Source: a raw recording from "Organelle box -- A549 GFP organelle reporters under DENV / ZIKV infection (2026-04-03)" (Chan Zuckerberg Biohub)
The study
Live A549 human lung adenocarcinoma cells, each well carrying one GFP-tagged organelle marker, were imaged in 3D every 6 h on a spinning-disk confocal, in two uninfected replicate wells, a dengue-virus well and a Zika-virus well.

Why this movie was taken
It is one of several fields from dengue well C4, collected as part of a survey of organelle markers under infection; it was not chosen for any event. Left panel: GFP-tagged RPL36, a ribosome marker, as the archive's maximum projection, which may not span the whole cell depth. Right panel: label-free phase of the same field, one plane, reconstructed from brightfield. 0.352 µm per pixel. Four frames, at 0, 6, 12 and 18 h after the first; filming began a few hours after virus was added, exact delay and dose not given. No channel reports which cells are infected. GFP is reduced in size and shown at fixed contrast with gamma 0.7; the brightest parts can saturate. No correction for bleaching, drift or focus was added. Cells can move, divide or detach unseen between frames. Machine-predicted nucleus and membrane channels are not shown. Fields of one well may overlap and are not independent replicates.

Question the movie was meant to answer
The record states none for this field; in general, do the distribution or level of GFP-RPL36, or the cells' shape and number, change over 18 h in a dengue-virus well, or stay the same?

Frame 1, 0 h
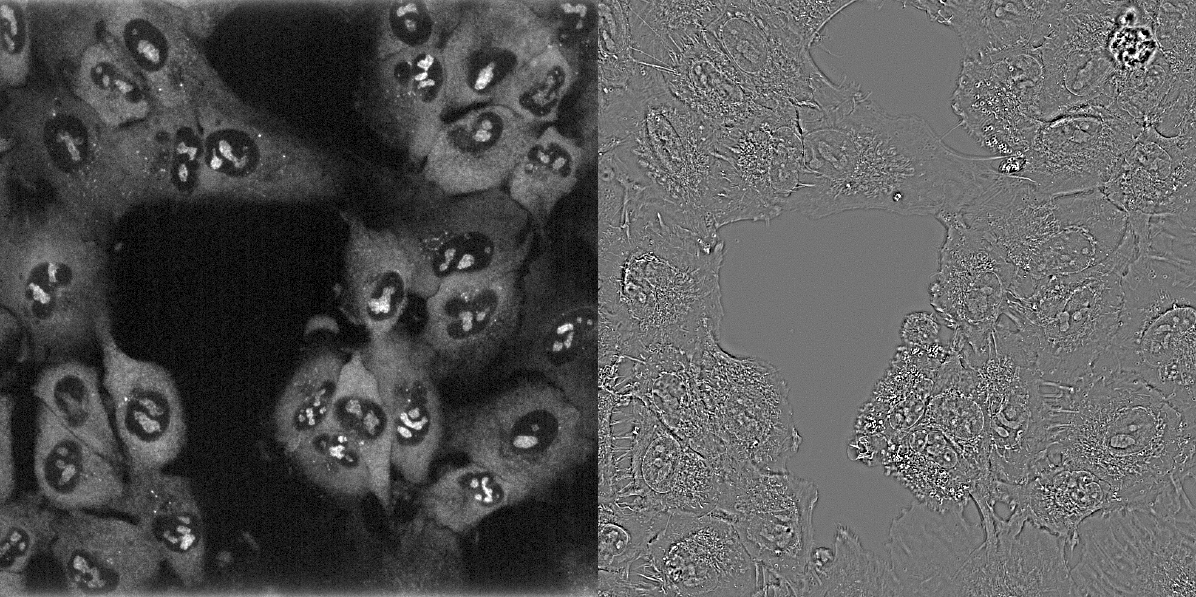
A549 cells make ribosomes in their nucleoli and use them in the cytoplasm, and GFP-RPL36 marks both ends of that route. RPL36, a protein of the large subunit, is made in the cytoplasm, imported into the nucleus, built into pre-60S particles in the nucleolus, and exported for final maturation. That traffic fits what the cells show now: bright, often lobed or multiple nucleoli, a diffuse cytoplasmic pool, and a dark nucleoplasm, where particles in transit are few. The marker reports where the protein is, not how fast ribosomes are made or used.

Dengue virus replicates on ER membranes and depends on host ribosomes to translate its polyprotein, so the well tests whether infection disturbs this distribution or the cells themselves. At this early point, nothing here identifies an infected cell.

The cells are mostly flat and spread, forming a patchy sheet with thin lamellae bordering open, cell-free spaces. Marker level and nucleolar shape already vary between neighbours, probably reflecting expression, cell cycle and thickness. Scattered cytoplasmic puncta are of unknown identity. One cell beside the large gap has small extra dark compartments near its nuclei, possibly micronuclei, which are common in cancer lines. A few rounded, highly textured bodies in phase are probably dying cells or remnants.

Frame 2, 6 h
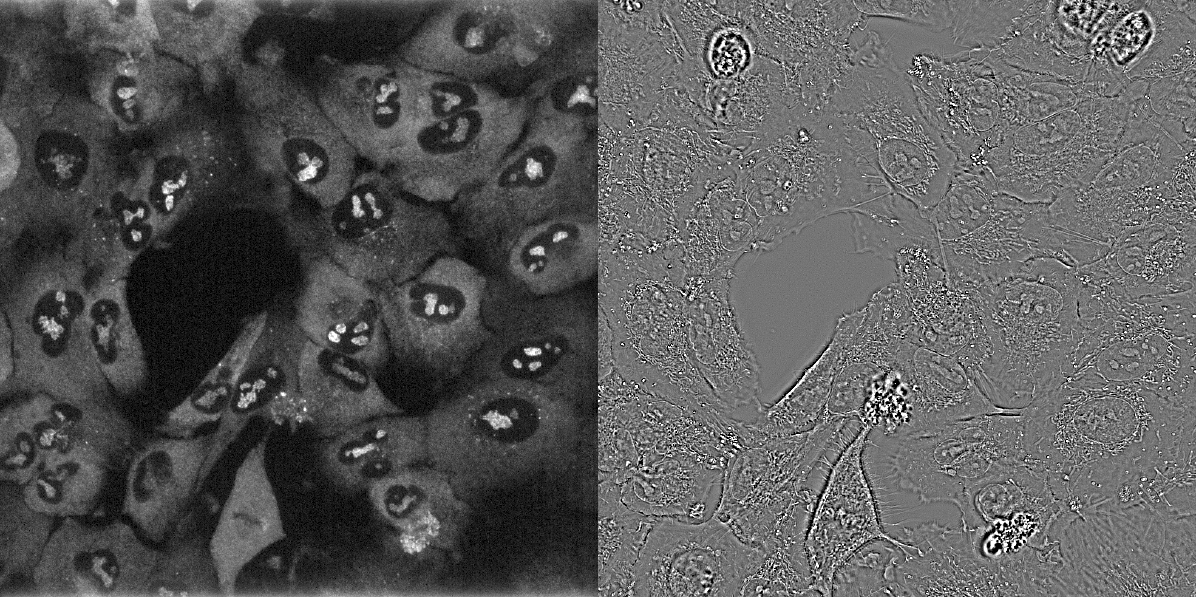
The cells spread and crawl into the open spaces: the upper gap narrows to a strip, the central one shrinks to roughly a third of its area (from about 4,500 to 1,600 square micrometres), and the compact group beside it loosens as elongated cells extend along its margin. Free edges normally release epithelial cells to migrate. Division may add cells, but six-hour sampling prevents following individuals.

Ribosome production and use keep the same broad layout, with RPL36 in nucleoli and cytoplasm and low in nucleoplasm. Typical nucleolar and cytoplasmic levels barely change, although that does not exclude infection.

One tapered cell is an exception: its RPL36 is almost uniform, with a thin dark bar about 10 µm long and no bright nucleolus. It is probably mitotic, with nucleoli disassembled and a chromosome plate seen edge-on excluding ribosomes. It is not rounded, but fine fibres run from its thickened margins, and cells entering mitosis leave such retraction fibres as they withdraw their edges (PMC9106588). Uninfected cells in this study include spread cells of the same kind, so it need not reflect the virus. A nucleus outside the projected depth remains a less likely reading.

Granular, highly textured bodies are more numerous, about five large ones against one before, two with RPL36-bright clumps, and some lie against spread cells. They are probably dying cells or debris; ordinary turnover and viral injury cannot be separated from this field alone.

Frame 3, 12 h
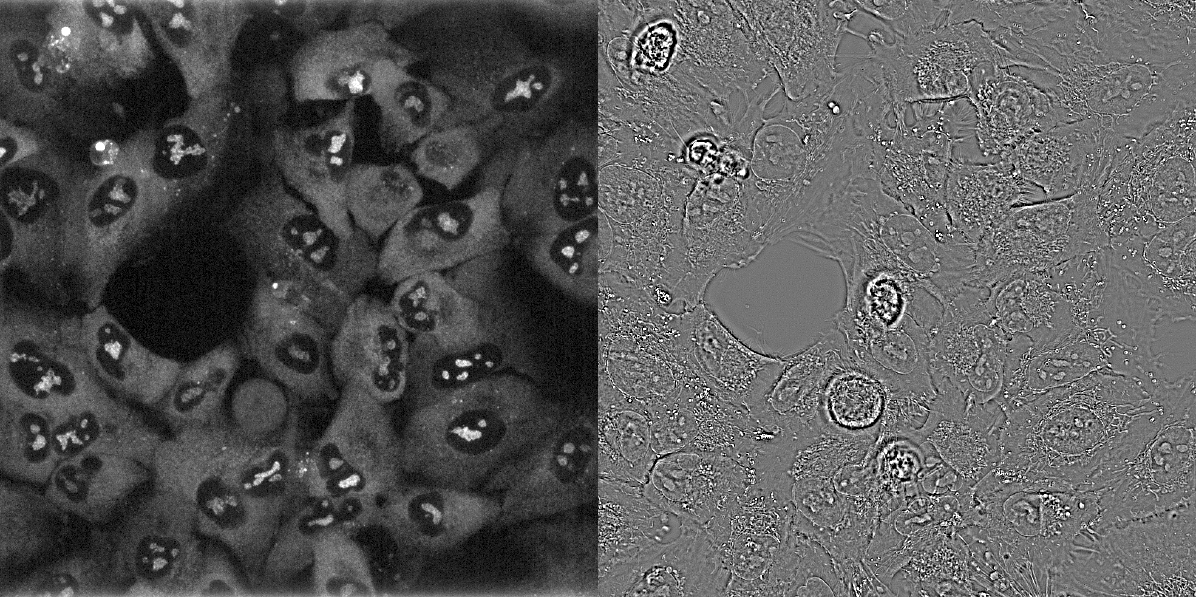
The cells keep closing the central gap, which loses about a further third of its area. They advance mainly from the side where the spike-like cell stood: that cell is gone from there, and spread cells now hold a smooth, concave margin. The opposite margin gives a little ground. Thin lamellae probably do much of this work. They carry little RPL36, so some dark areas are cell-covered in phase, and darkness alone does not mean an opening.

One cell below the gap has rounded up, to nearly 20 µm across. Its RPL36 is even and without nucleoli, as expected in mitosis, when nucleoli disassemble, although chromosomes are not resolved and detachment remains possible. To the upper right, two neighbouring cells have small, indistinct nuclei with faint nucleolar signal. They could be new daughters rebuilding nucleoli, but no division was seen.

Most other cells retain bright nucleoli and diffuse cytoplasmic RPL36 at levels close to those six hours earlier, so ribosome distribution shows no general response. About four large, highly textured bodies are present, some containing bright RPL36 clumps; scattered death or debris remains likely, but its cause, viral or otherwise, is unresolved.

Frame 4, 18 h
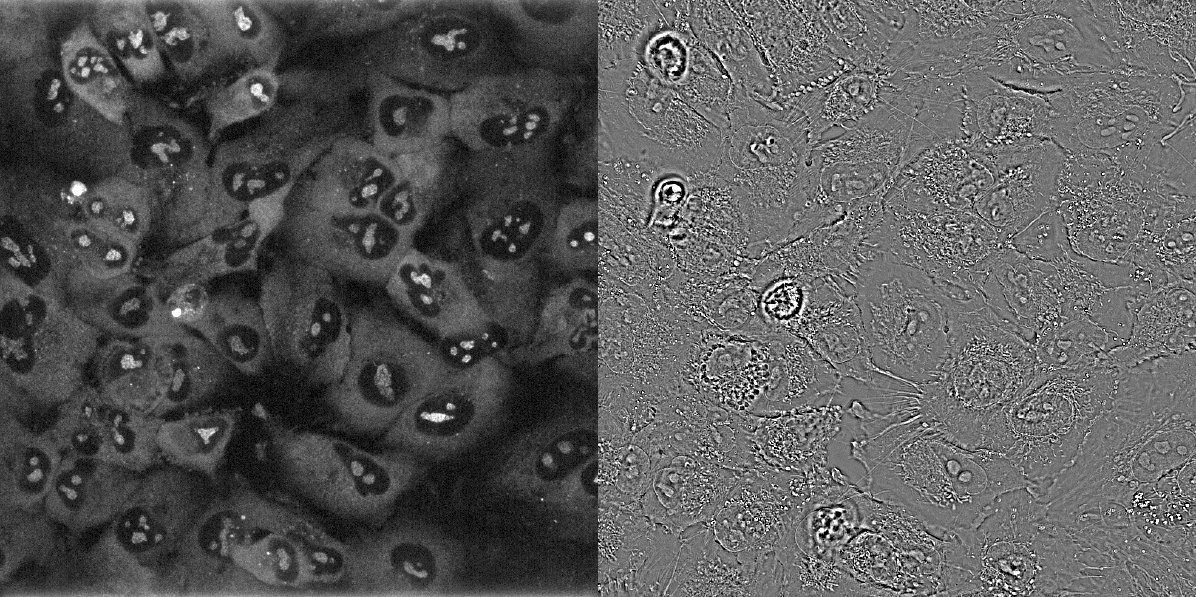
The sheet has closed the large central gap: spread cells now occupy it, including elongated ones with their nuclei over former open ground. Migration and spreading probably did most of this, perhaps helped by division. A narrow opening remains lower down, near where the rounded cell sat, edged by fine fibres that look like retraction fibres. That cell is no longer recognisable, so it may have divided and respread, or detached.

Around the two upper-right cells with faint nucleoli, nuclei now show distinct ones. This fits nucleolar rebuilding after mitosis, though identities cannot be traced across six hours.

One cell left of centre now has its perinuclear cytoplasm packed with round inclusions about 2 µm across in phase, while its nucleolus stays bright. They look like vacuoles. Two other fields of this dengue well contain cells filled with larger vacuoles that exclude RPL36 at this time, and no such cell was seen in three uninfected fields, so a response to infection is plausible; lipid storage or other stress remains possible. Zika virus, a relative, makes infected cells form vacuoles from swollen ER (PMC6971992). Textured bodies with bright RPL36 clumps persist without obvious widespread death.

Across 18 h, RPL36 keeps its nucleolar and cytoplasmic pattern while cells rearrange. This shows no general ribosome redistribution, but cannot exclude changes in translation or effects limited to infected cells.

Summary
A549 cells assemble ribosomal subunits in nucleoli and use the finished ribosomes in the cytoplasm. GFP-RPL36 shows both ends of this route, with bright nucleoli, a low nucleoplasmic signal and a diffuse cytoplasmic pool. Interphase cells keep that layout at 0, 6, 12 and 18 h.

Meanwhile the cells close their sheet. The central gap shrinks from about 4,500 square micrometres at 0 h to 1,600 at 6 h and 1,000 at 12 h, and by 18 h cells occupy it, leaving only a narrow opening. Migration and spreading probably did most of this. Division probably contributed: a tapered cell at 6 h and a round one at 12 h lack nucleoli, as expected in mitosis, and two neighbours at 12 h have faint nucleoli, as in early G1. No division was followed from start to finish.

Large textured bodies, some with RPL36-bright clumps, rise from one at 0 h to four or five from 6 h, suggesting some death or debris without widespread loss of cells. One cell has vacuole-like inclusions at 18 h.

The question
This movie answers the question partly. RPL36 shows no general redistribution, and its level is nearly constant: typical nucleolar signal changes by a few percent and typical cytoplasmic signal falls about 5% from 0 to 18 h, no more than in uninfected fields, although these are whole-field estimates and cell-to-cell variation is large. Cell arrangement does change: the gap closes, and a rough eye count of nuclei rises from about 30 to about 45, through division, immigration or both. Most cells stay spread. Uninfected fields also fill their gaps, so closure is not a sign of infection.

Two features set the dengue well apart from three uninfected fields in two wells. Large textured bodies appear in all three dengue fields examined, mostly after the first frame, with none of comparable kind in the uninfected ones; strongly vacuolated cells appear in two sibling dengue fields by 12 to 18 h. This suggests cell injury in a minority of cells from infection, but it rests on one dengue well, infected cells are unmarked, and one body was already present at the first frame. Unchanged shape does not mean uninfected: in other work, A549 cells nearly all infected with dengue looked like mock-infected ones at 28 h (PMC3966871). A stable RPL36 pattern also does not show that translation is unchanged.

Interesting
1. The tapered cell at 6 h has a thin dark bar about 10 µm long, no nucleoli and fine retraction-like fibres along its margins. It is probably in metaphase, with its chromosome plate edge-on, before or without full rounding. Similar spread, nucleolus-free cells occur in uninfected wells, so this is probably how these A549 cells often divide. Confidence is moderate. A DNA dye with imaging every few minutes would test it.

2. Some textured bodies carry RPL36-bright clumps (6, 12 and 18 h). Dying cells may condense ribosomes or nucleolar remnants, or neighbours may have engulfed debris; autofluorescence is another explanation. Confidence is moderate that they are dying cells, low about the clumps. Caspase and membrane-integrity dyes, unlabelled cells and z-stacks would separate these, and viral antigen staining would test a link to infection.

3. One cell left of centre at 18 h has perinuclear vacuole-like inclusions about 2 µm across yet keeps its nucleoli. It may be a milder form of the vacuolation in sibling dengue fields, where vacuoles exclude RPL36. Zika virus causes ER-derived vacuoles (PMC6971992), so swollen ER is a candidate; lipid droplets or swollen lysosomes are others. Confidence is high that the texture is unusual, low to moderate about a link to infection. ER, lipid and lysosome markers with dengue NS3 or dsRNA staining would decide.

